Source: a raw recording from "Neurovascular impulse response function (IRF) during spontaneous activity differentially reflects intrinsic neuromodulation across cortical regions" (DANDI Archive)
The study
The authors image the dorsal cortex of awake, head-fixed mice by wide-field microscopy during spontaneous activity, to ask whether the coupling between neuronal activity and blood vessels depends on neuromodulation and arousal, and whether it differs across cortical regions.

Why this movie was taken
It is one of many resting-state runs, not chosen for its content; it may be uneventful. Male Thy1-jRGECO1a mouse, 111 days old, with a GRAB-NE sensor; no stimulus. One hemisphere is shown, front up, midline at left. Four simultaneous panels, brighter meaning more, left to right: neuronal calcium (jRGECO1a dF/F), norepinephrine (GRAB-NE dF/F), total hemoglobin change (blood volume), deoxyhemoglobin change. Processed change-from-baseline movies, lightly smoothed, 2 frames averaged (about 0.2 s per frame), 0 to 37.4 s, from late in the run. Black is outside the brain mask. Single cells are not resolved; vessel outlines or dimming in panels 1-2 can be artefacts. No motion or bleaching correction was added for this clip. Scale not recorded. Separately recorded pupil diameter (fraction of eye; run median 0.30): about 0.25-0.29 until 12 s, peak 0.41 at 13.5-15 s, 0.31-0.35 from about 18 s, 0.39 at 33-34.5 s. Whisking stayed low.

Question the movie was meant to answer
How do calcium, norepinephrine, blood volume and deoxyhemoglobin vary over time and across the cortex, and how do they relate to each other and to pupil size?

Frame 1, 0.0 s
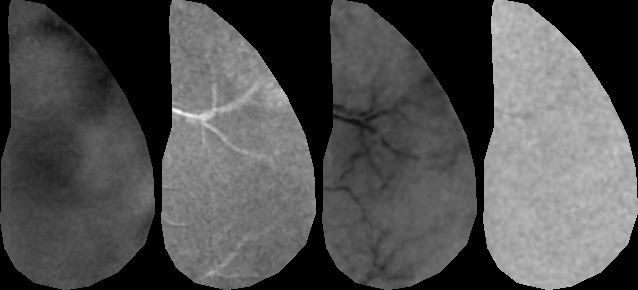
The dorsal cortex of an awake mouse matches its blood supply to its activity. Active neurons and astrocytes signal to arterioles, which normally dilate within a second or two and deliver more oxygen than is used, so blood volume rises and deoxyhemoglobin falls. Locus coeruleus axons release norepinephrine across the cortex during arousal, which alters neuronal excitability and can constrict vessels directly or through astrocytes. The recording asks how these influences combine, with jRGECO1a reporting pooled neuronal calcium, GRAB-NE reporting norepinephrine, and the pupil tracking arousal.

The mouse starts in a low-arousal state, its pupil below the run median. Neuronal calcium is low and uneven: weakest along the anterolateral margin and in a medial patch at mid-hemisphere, and higher lateral to that patch, probably in somatosensory cortex. Blood volume is low in the tissue and lowest along branching surface vessels, while deoxyhemoglobin is high and nearly uniform, together suggesting reduced inflow. The thick trunk running to the midline has the layout of a vein draining toward the sagittal sinus, and the finer branches behind it may be arteries, but neither stands out in deoxyhemoglobin yet. GRAB-NE is intermediate and even across the tissue; its bright vessels probably reflect reduced light absorption by blood, not local norepinephrine release. One frame cannot show whether these signals are rising or falling.

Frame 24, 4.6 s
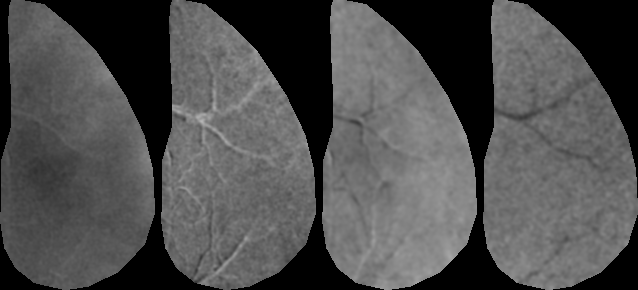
The cortex produces two brief, local bouts of neuronal activity on top of a slow rise and fall of blood volume that does not simply follow them. Calcium rises in two foci in the lateral and central cortex at 0.8 to 1.0 s, probably in sensorimotor areas, and again more weakly at 3.4 to 3.8 s in the anterior focus, central cortex and a posterolateral focus. Blood volume peaks about 0.6 s after the first bout, at 1.4 s, but bottoms out at 2.6 s and is already recovering from 2.8 s, before the second bout begins. It peaks at 4.2 s. That recovery therefore cannot have been started by the second bout, although the bout may have added to it.

Deoxyhemoglobin is high during both bouts, highest at 3.4 s, and falls as volume rises, as expected when inflow brings in more oxygen than neurons use. Fine posterior branches gain volume by 3.6 s without being high in deoxyhemoglobin, so they are probably dilating arteries. The large trunk swings in deoxyhemoglobin with the tissue but further, as a vein full of draining blood should.

GRAB-NE rises at 3.0 s, when blood volume is low, and falls by 3.8 s as volume recovers, so blood absorption may contribute. The pupil stays small, giving no sign of arousal.

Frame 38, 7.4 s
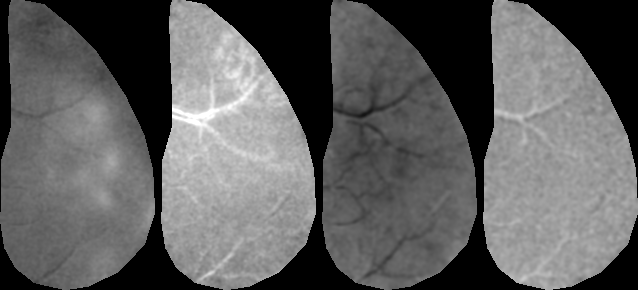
The cortex loses blood volume despite a strong new burst of neuronal activity, so flow does not simply follow local activity here. Calcium rises near the anterolateral margin at 5.0 s, peaks just behind it at 5.6 s, then appears farther back and toward the midline by 6.4 s, either as a travelling wave or as areas firing in turn. Volume is already falling from its 4.2 s peak when the burst begins, recovers only slightly around 5.6 to 6.2 s, and then drops to its lowest at 7.0 to 7.2 s. Three lateral foci are active by 7.4 s, as volume begins to recover.

Deoxyhemoglobin rises partway from its 4.8 s low by 5.4 s, stays on a plateau below its earlier level until 6.8 s, and climbs only from 7.0 s as volume bottoms out, consistent with reduced inflow during continued oxygen use. The trunk moves with the tissue and overshoots it by 7.4 s, in keeping with a vein.

GRAB-NE reaches its highest level so far at 7.4 s. It stays high as volume starts to recover, which blood absorption alone does not explain; norepinephrine may be contributing to the constriction, although the pupil remains small.

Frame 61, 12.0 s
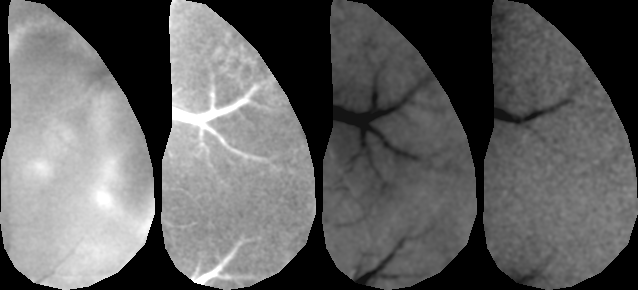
The cortex moves from brief local bouts to nearly hemisphere-wide neuronal activation, probably the start of an arousal. During and just after the 7.4 to 7.6 s bout, blood volume rises from 7.8 s, notably in a posterior branch that is probably a dilating artery, and deoxyhemoglobin falls. Volume sinks again by 8.8 s, before lateral neurons fire at 9.0 s, and deoxyhemoglobin peaks at 9.2 s; both are recovering by 9.6 s. Anterior and lateral foci return at 11.0 to 11.2 s; by 12.0 s calcium is high almost everywhere, strongest at lateral and medial foci, as the pupil starts to widen.

Deoxyhemoglobin drops sharply from 11.6 s across the tissue. Volume rises modestly until 11.6 to 11.8 s and then falls by about 1 micromolar everywhere within one frame at 12.0 s, most of all in the trunk. Faster flow could explain the early oxygenation, but so abrupt a shared loss suggests brain movement or venous compression, perhaps from a small body movement accompanying the arousal. Body movement was not shown, and whisking stayed low.

Tissue GRAB-NE does not clearly exceed its 7.4 s level. Its rapid fall by 8.2 s, as volume rose, favours a large contribution from blood absorption.

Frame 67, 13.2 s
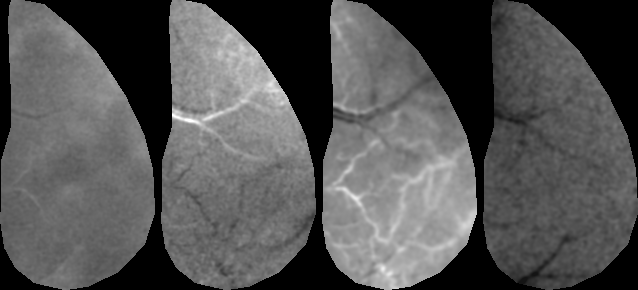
The arteries dilate just as the neuronal burst dies away, giving the delayed vascular response expected after near-global activation. Calcium starts falling across the hemisphere by 12.4 s, and its lateral and medial foci have faded by 13.0 s. Meanwhile a branching network gains blood volume, posteriorly at 12.4 to 12.6 s and then toward the midline and front by 13.0 s, about 1 s after the calcium peak. It does not stand out as high in deoxyhemoglobin, so it is probably the pial arteries, and for the first time they gain more volume than the tissue around them. The trunk refills from its volume deficit, while deoxyhemoglobin falls in the tissue by 13.2 s and lower still in the trunk and a posterior branch, probably veins carrying oxygen-rich blood. A high-volume line along the trunk may be an accompanying artery, or slight brain motion.

GRAB-NE jumps to its highest level at 12.2 s with little volume change, as the pupil widens. Its later fall is deepest posteriorly, where volume rises, and vessels there turn dark, pointing to blood absorption. Yet tissue GRAB-NE at 13.0 to 13.2 s is still about 1% above its level at 4.0 to 4.4 s, when volume was similar, so norepinephrine has probably been released.

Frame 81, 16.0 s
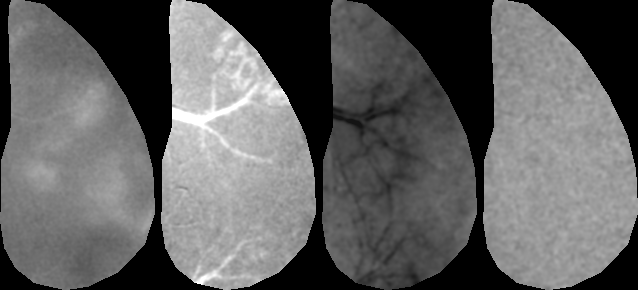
A second, nearly hemisphere-wide wave of neuronal activity peaks at 13.8 s, about two-thirds as strong as the first, yet the arteries add no further dilation. Calcium rises from 13.4 s, strongest in central cortex, and retreats to a lateral focus by 14.2 s. The pial arterial network is already fading by then, an anteromedial branch last of all. Volume drifts down and then drops sharply at 15.6 s, and tissue deoxyhemoglobin climbs from its 13.4 s low, consistent with reduced inflow during continued oxygen use. The trunk's deoxyhemoglobin falls and rises together with the tissue, only further, as in a vein. At 15.6 s volume falls by about 1 micromolar, the trunk plunges and calcium steps up broadly, all in one frame, so a small movement may contribute to that step. New calcium foci stand out anterolaterally, medially and posterolaterally at 16.0 s.

GRAB-NE climbs to about 1.8% by 16.0 s while the pupil is still near its peak. Lower volume explains only part of this, because similar troughs before 11 s averaged about 0.5%. Norepinephrine has probably risen with arousal, and it may be helping to cut the dilation short, but the movie cannot show that it causes the constriction.

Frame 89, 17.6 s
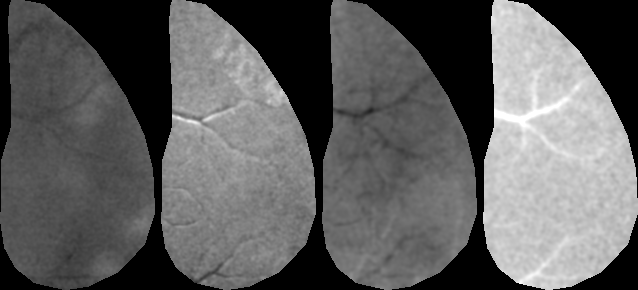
The cortex stays short of blood after its arousal-related dilation, and its blood becomes progressively less oxygenated. Neuronal calcium falls from 16.2 s; a posterolateral patch outlasts the rest until about 17.0 s while central cortex becomes quiet, and by 17.4 s only weak anterolateral and posterolateral-margin foci have returned. With volume still low, deoxyhemoglobin climbs, probably because inflow stays reduced while oxygen use continues. The trunk and a posterior branch exceed the tissue from 16.2 s and stand out most at 17.6 s, so they are very probably veins, now carrying away oxygen-poor blood. Volume begins to recover at 17.6 s, most clearly laterally and posteriorly, but deoxyhemoglobin has not yet fallen.

GRAB-NE stays high, at about 1.0 to 2.2%, until 17.4 s and then drops as volume returns. Blood absorption can explain that last drop, but not the sustained level, which is about 1% above that of equally deep volume troughs before the arousal. The pupil is narrowing yet still wide, so lingering norepinephrine is likely, and it may help keep the arteries constricted. The trunk's paired edges and abrupt swings suggest slight brain motion.

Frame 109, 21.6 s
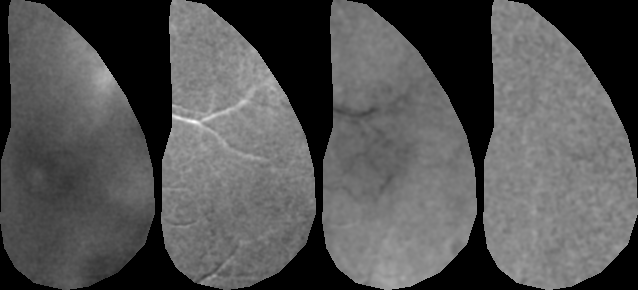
The cortex goes through another cycle of blood-volume loss and recovery lasting about 3 s, with no matching pupil dilation. A posterior calcium burst at 18.2 s coincides with a partial volume recovery and falling deoxyhemoglobin, but volume then sinks to its lowest at 19.2 to 19.8 s. A fine central network, probably pial arteries, stands out as the lowest, although it falls in step with the tissue rather than ahead of it. Neurons also reach their quietest so far at 19.8 s, most of all in central and anterolateral cortex, so inactivity may have helped withdraw the inflow. Deoxyhemoglobin peaks just after, at 20.0 s, most strongly in the draining trunk. It falls from 20.4 s alongside the returning volume, apart from a brief rebound at 21.0 s, and reaches baseline by 21.4 s, probably as fresh blood washes through.

Central cortex regains volume least, and its neurons are mostly quieter than their surroundings, which suggests some local coupling. A new anterolateral burst appears at 21.6 s, too late to have caused the recovery.

GRAB-NE is high through the trough and falls as volume returns, favouring blood absorption. It is still about 0.5% above what volume predicts until about 20 s, perhaps norepinephrine left over from the arousal.

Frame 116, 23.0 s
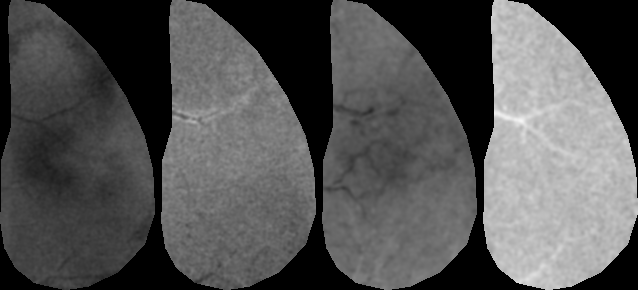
The cortex enters another low-volume, oxygen-poor phase although the anterolateral burst should have favoured dilation. The burst fades by 22.0 s, lateral foci outlast it to 22.4 s, and by 23.0 s neurons are quiet almost everywhere, most of all in medial-central cortex and at the former anterolateral focus. Blood volume falls from 21.6 s in central, medial, lateral and posterior arteries alike. The central network, probably pial arteries, starts lower than the rest and so stands out first, and a medial branch farther back becomes visible as the shared decline continues. That argues for a hemisphere-wide reduction of inflow, with a standing difference between regions, rather than a constriction spreading from the center. Tissue deoxyhemoglobin rises by 22.4 s, and the trunk rises with it and exceeds it from 22.6 s, as a vein full of the same draining blood would.

GRAB-NE fluctuates around its baseline without a clear trend and does not rise as volume falls, so neither norepinephrine release nor volume-linked absorption is evident here. The pupil shows no peak. The GRAB-NE trunk fades as its deoxyhemoglobin rises, so changing oxygenation may also alter the signal along vessels.

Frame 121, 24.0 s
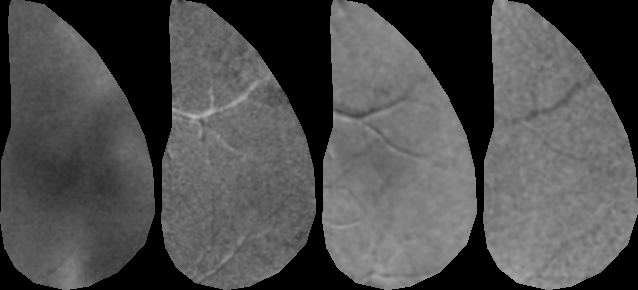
The cortex refills with blood and abruptly loses deoxyhemoglobin, ending the low-volume phase about 3.5 s after the previous trough. Neurons reactivate broadly at 23.2 s, with central, anterolateral and posterolateral foci by 23.4 s. Volume starts to recover by 23.4 to 23.6 s, so soon that the burst probably adds to a dilation already under way. By 24.0 s activity persists at the lateral margin and posteriorly, while central cortex is quiet and lowest in tissue volume, again suggesting some local coupling.

Tissue deoxyhemoglobin falls modestly at 23.6 s, then sharply by 23.8 s. The trunk's anterolateral branch is below the tissue at 23.8 s, one frame before its medial end, a hint that oxygen-rich blood drains toward the midline. The fall is very fast for washout alone. The trunk's 0.2 s volume plunge at 23.2 s comes in the same frame as the broad calcium rise, as at 12.0 and 15.6 s, and has no deoxyhemoglobin counterpart, so a small movement that shifts the brain or squeezes the vein may accompany these activations.

GRAB-NE falls as volume rises, most clearly anteriorly, favouring blood absorption here; the pupil shows no peak.

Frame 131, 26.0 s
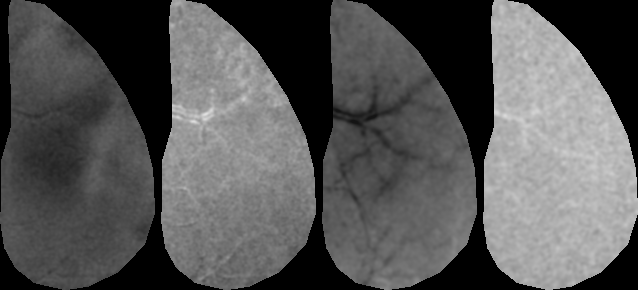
The cortex loses its newly regained blood within half a second, and volume then declines further despite another broad neuronal burst. By 24.4 s tissue volume and deoxyhemoglobin fall together, most deeply in the trunk. Oxygen-rich washout alone would not lower volume, so the vein may have partly emptied or shifted; the trunk's plunge at 24.2 s again coincides with the calcium rise, as a small movement would produce.

Calcium is high across central and medial cortex at 24.4 s and posteriorly at 24.6 s. Posterior cortex keeps more volume throughout, but after calcium falls at 25.0 s, volume declines there too. Between 25.2 and 25.8 s central, lateral, medial and posterior arteries all lose volume together. The central network, probably pial arteries, merely ends lowest because it started lowest, so inflow seems to fall across the hemisphere rather than from the center outward. Deoxyhemoglobin climbs from 25.4 to 26.0 s, when the trunk's medial end and a branch exceed the tissue, as expected in veins after reduced inflow.

GRAB-NE jumps as volume falls and stays higher anteriorly, where volume is lower. The pupil widens only slightly, so blood absorption probably dominates.

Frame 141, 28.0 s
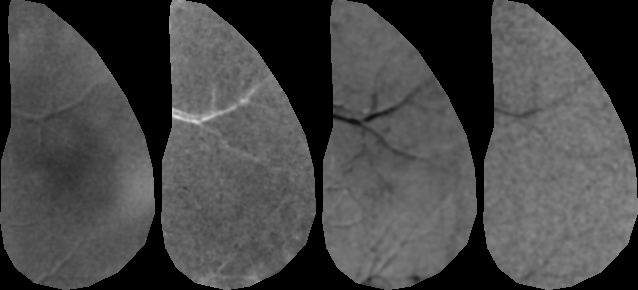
The cortex ends its oxygen-poor phase as a new burst of neuronal activity is followed by a brief, partial refilling. Neurons are quiet at 26.4 to 26.6 s, most of all anterolaterally and in central-medial cortex, where the probable arterial network is lowest in volume and deoxyhemoglobin high. Calcium returns broadly at 26.8 s, with paired foci in that same central-medial cortex by 27.0 s and posterolateral activity. The network is still depleted at 27.2 to 27.4 s, refills most by 27.6 to 27.8 s, and is already declining slightly at 28.0 s. A delay of under 1 s is plausible for neuron-driven dilation. However, recoveries have repeated about every 3 s since about 18 s, so a slow vascular oscillation, possibly paced by neurons, may contribute.

Tissue deoxyhemoglobin falls from 27.2 s and the trunk follows almost at once, about a tenth of a second behind at most, swinging below the tissue by 28.0 s because its changes are larger.

GRAB-NE falls at 26.4 s and drifts up again by 27.4 s while volume hardly changes. These shifts are close to the frame-to-frame noise, and the pupil widens only slightly at 27 s, so they are weak evidence for release.

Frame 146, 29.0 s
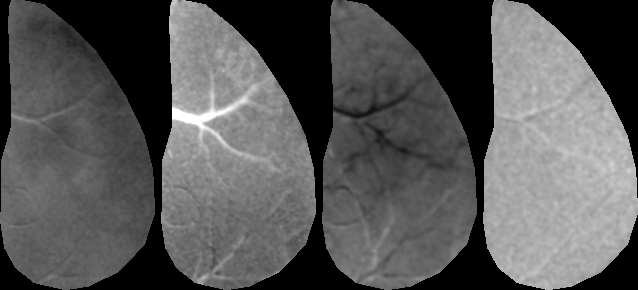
The cortex loses blood again within a second of refilling, and volume ends lowest where neurons are quiet. Central calcium is already low at 28.0 s, and the probable arterial network loses volume from then on, together with the lateral arteries. The quiet zone spreads anterolaterally and is deepest at 28.8 s, while a lateral focus that flares at 28.0 to 28.4 s gives way to a posterolateral one. A posterior branch keeps its volume without standing out in deoxyhemoglobin, so it is probably an artery still dilated. This suggests regional coupling within a shared oscillation. By 29.0 s calcium recovers centrally, too recently for a vascular response.

Tissue deoxyhemoglobin climbs from 28.4 s to 29.0 s, 2 to 3 s after the previous high phase. The trunk climbs with it, about 0.1 s behind at most, and exceeds it by 29.0 s; the abruptness may include motion.

GRAB-NE rises, most anteriorly, as volume falls, while the volume-rich posterior branch is dark in GRAB-NE. The pupil is only slightly wider than before, so blood absorption remains the likelier main cause.

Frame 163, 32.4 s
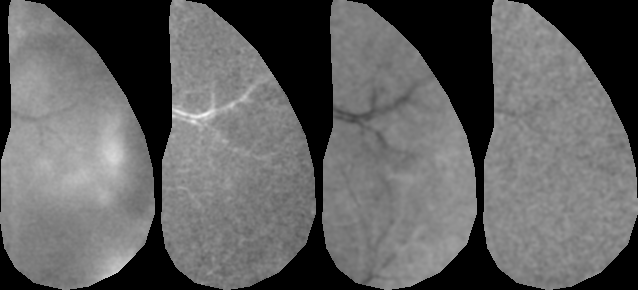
The cortex passes through another partial refill and loss of blood, then enters a second nearly hemisphere-wide activation, probably the start of another arousal. Central neurons fall quiet from 29.6 s, most deeply in a central-medial band at 30.2 to 30.8 s. Tissue volume recovers and deoxyhemoglobin falls by 30.2 s, but the probable arterial network in this quiet zone stays lower than elsewhere and sinks again by 30.6 s, again suggesting local coupling. Deoxyhemoglobin climbs once more to a peak at 31.6 s.

Weak foci at 31.2 to 31.4 s give way to broad calcium by 31.8 s, strongest by 32.4 s at a lateral focus, as the pupil begins to widen toward its 33 s peak. Volume rises from 31.8 s, and by 32.4 s the network has refilled, lateral tissue has gained volume and deoxyhemoglobin has dropped, a delay plausible for neuron-driven dilation. The trunk gains a similar amount but remains lower than the tissue around it.

GRAB-NE peaks at 31.2 to 31.4 s in every region, about 1% above what the low volume predicts and before the broad activation, so a brief release ahead of pupil dilation is plausible. It falls as calcium climbs, arguing against optical crosstalk as its main driver.

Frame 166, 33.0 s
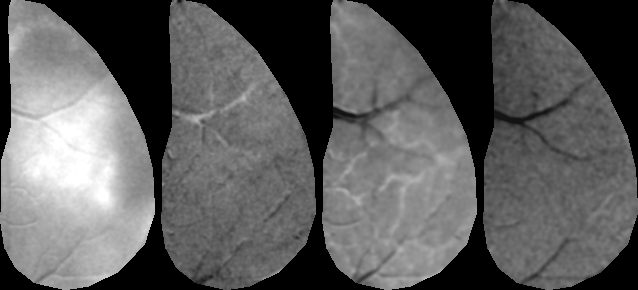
The second arousal fully recruits the central cortex, and the pial arteries there dilate within about a second. Neuronal calcium builds from central-medial cortex at 32.6 s, saturates the display across central cortex at 32.8 s and begins to ease by 33.0 s, when a focus at its posterolateral edge persists; anterior and lateral-margin neurons respond less. A branching network in central, lateral and medial cortex gains volume at 32.8 s and stands out clearly by 33.0 s without being high in deoxyhemoglobin, which supports its identity as arteries. Dilation is clearest where calcium is highest, in line with local coupling on top of a broader arousal drive.

Deoxyhemoglobin keeps falling in the tissue, as oversupply of oxygen predicts. The trunk and a posterior branch fall with it and further, as veins draining oxygen-rich blood. The trunk also loses volume in the same frame as the calcium surge at 32.6 s, as in earlier activations, so a small movement or venous compression may lower its readings.

Tissue GRAB-NE falls a little despite the widening pupil and intense calcium. Its level is about what the rising volume alone predicts, which fits blood absorption and argues further against crosstalk.

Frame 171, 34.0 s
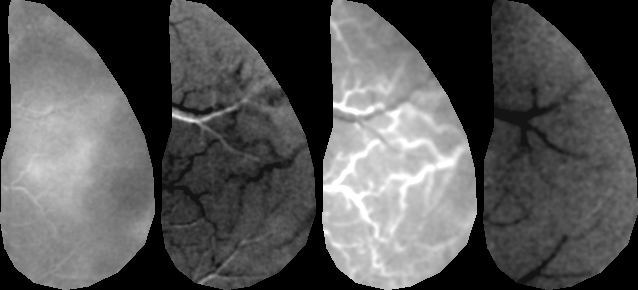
The pial arteries dilate strongly across the hemisphere while the neuronal burst that preceded them subsides. Calcium shifts to the lateral edge of central cortex at 33.2 to 33.4 s, then fades, leaving a small medial focus at 33.8 s and a quiet lateral margin. The arterial network gains volume throughout, most steeply from 33.2 to 33.8 s, including its lateral trunk beside quiet tissue. Dilation conducted upstream along vessel walls, known from other work, or a shared arousal drive could explain this wider reach. The line beside the vein now shows side branches and persists, so it is very probably an accompanying artery rather than motion.

Deoxyhemoglobin pauses until 33.4 s, then falls across the tissue and deepest in the trunk and its tributaries by 34.0 s, as expected when inflow exceeds oxygen use.

GRAB-NE rises at 33.2 to 33.4 s despite growing volume, so some release near the pupil peak is plausible. It then falls, with the arteries turning dark, pointing to blood absorption.

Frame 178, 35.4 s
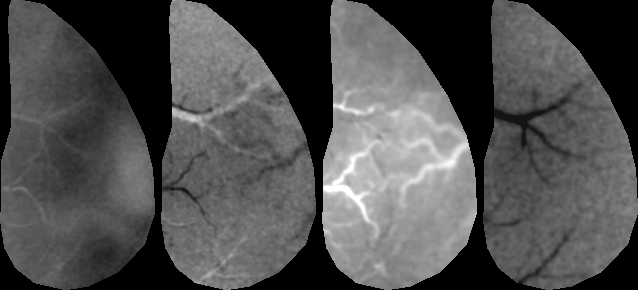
The pial arteries hold their fullest dilation from about 34.2 to 34.8 s, some 1.4 to 2 s after the calcium peak, and then begin to relax as central neurons fall quiet. Most of the arterial network is at the top of the display then, so its true peak is hidden, but tissue volume shows the same plateau. By 34.4 s even the large vein has filled to the level of the tissue around it, so blood has spread through the whole vascular bed. Calcium shrinks to a medial focus by 34.4 s; by 34.8 s a lateral group is active and spreads backward along the margin to 35.4 s, while central, anterolateral and posterior patches are quiet. Volume falls from 35.0 s, earliest in tissue and in posterior and anteromedial branches. Central and lateral arteries follow together, and the medial artery stays enlarged longest although its neighbours are quiet, so slower relaxation or greater dilation of that vessel matters more than local activity.

Tissue deoxyhemoglobin climbs gently from 34.8 s, while the veins remain low, still draining oxygen-rich blood.

GRAB-NE reaches its lowest level, near -2%, while volume is at its highest, and climbs back as volume falls, as blood absorption predicts. Its frame-to-frame dips are close to the noise.

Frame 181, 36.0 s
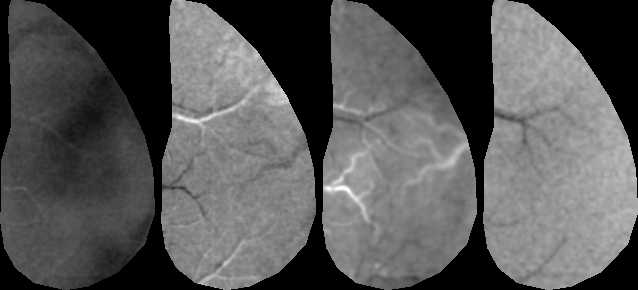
The cortex ends its arousal-related hyperemia: neurons quieten, arteries give up much of their dilation, and oxygen-poor blood builds up. The lateral calcium group fades by 35.6 s and is gone by 35.8 s, and by 36.0 s calcium is low almost everywhere, lowest in a band from anterolateral to central cortex. Tissue volume falls steadily, most anteriorly and anterolaterally, and the central arterial branches and lateral trunk narrow or empty at the same pace while the medial artery remains the most enlarged. This supports slower relaxation of that large artery, since nearby neurons are quiet. The accompanying artery also fades, and the vein beside it is again slightly lower in volume than the tissue.

Tissue deoxyhemoglobin climbs by about 0.7 to 1.3 micromolar every frame from 35.4 to 36.0 s, fitting reduced inflow with continued oxygen use. The veins rise too but stay below tissue, about a quarter of a second behind. Earlier in the clip they kept almost exact pace, so this is the clearest sign yet of veins still draining oxygen-rich blood.

GRAB-NE returns to baseline as volume falls, highest anterolaterally, where volume is lowest. With the pupil past its peak, reduced absorption probably explains that rise.

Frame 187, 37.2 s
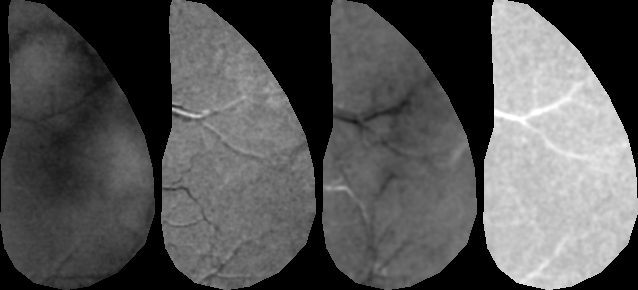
The cortex swings from hyperemia into another low-volume, oxygen-poor phase, much as it did after the first arousal. The central, posteromedial and lateral arteries lose their extra volume in step, passing back to baseline at about 36.8 to 37.2 s, after the posterior and anteromedial branches had done so. By 37.2 s a central branch stands out as depleted. The medial artery is the last to stay enlarged, with a short lateral segment still faintly so.

Tissue deoxyhemoglobin climbs steadily, probably because neurons still use oxygen as inflow falls. The vein's anterolateral arm exceeds tissue at 36.4 s, and its medial end and the posterior vein by 36.6 s. That one-frame lead is too small to establish a drainage order, but all the veins turn a little later than the tissue, as drainage predicts. The trunk is low in volume yet high in deoxyhemoglobin, so it carries strongly desaturated blood.

Anteromedial and lateral neurons reactivate by 37.2 s, too recently for a clear refill, while central-medial cortex is among the quietest areas.

Arteries lose their dark GRAB-NE outlines as they empty, fitting blood absorption. Tissue GRAB-NE rises to about 1% at 36.8 to 37.0 s and drops at 37.2 s with volume still low; one such step does not show that norepinephrine is waning.

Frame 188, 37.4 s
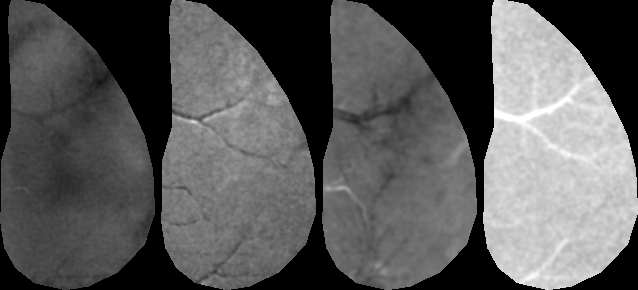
The cortex ends the recording still short of blood and oxygen. The lateral neurons that had just reactivated are already quieting, and calcium evens out across the hemisphere. Anteromedial activity persists and the central-medial trough becomes shallower. Tissue volume has not clearly recovered and deoxyhemoglobin stays high, most of all in the trunk and posterior vein. That fits reduced inflow with continued oxygen use, and 0.2 s is too short to expect a vascular response to this weak activity. The medial artery remains enlarged, and so does a short segment at the lateral margin.

The trunk and posterior vein flip from bright-edged to dark in GRAB-NE, with little matching change in volume or deoxyhemoglobin. Slight brain motion is therefore likelier than norepinephrine or absorption, and single-frame GRAB-NE vessel changes deserve caution. Tissue GRAB-NE hardly changes.

Across the clip, the two pupil dilations near 13.5 and 33 s accompany broad neuronal activation, and only then do the pial arteries gain clearly more volume than the surrounding tissue. In the smaller cycles between them, arteries and tissue rise and fall nearly together, without matching pupil peaks.

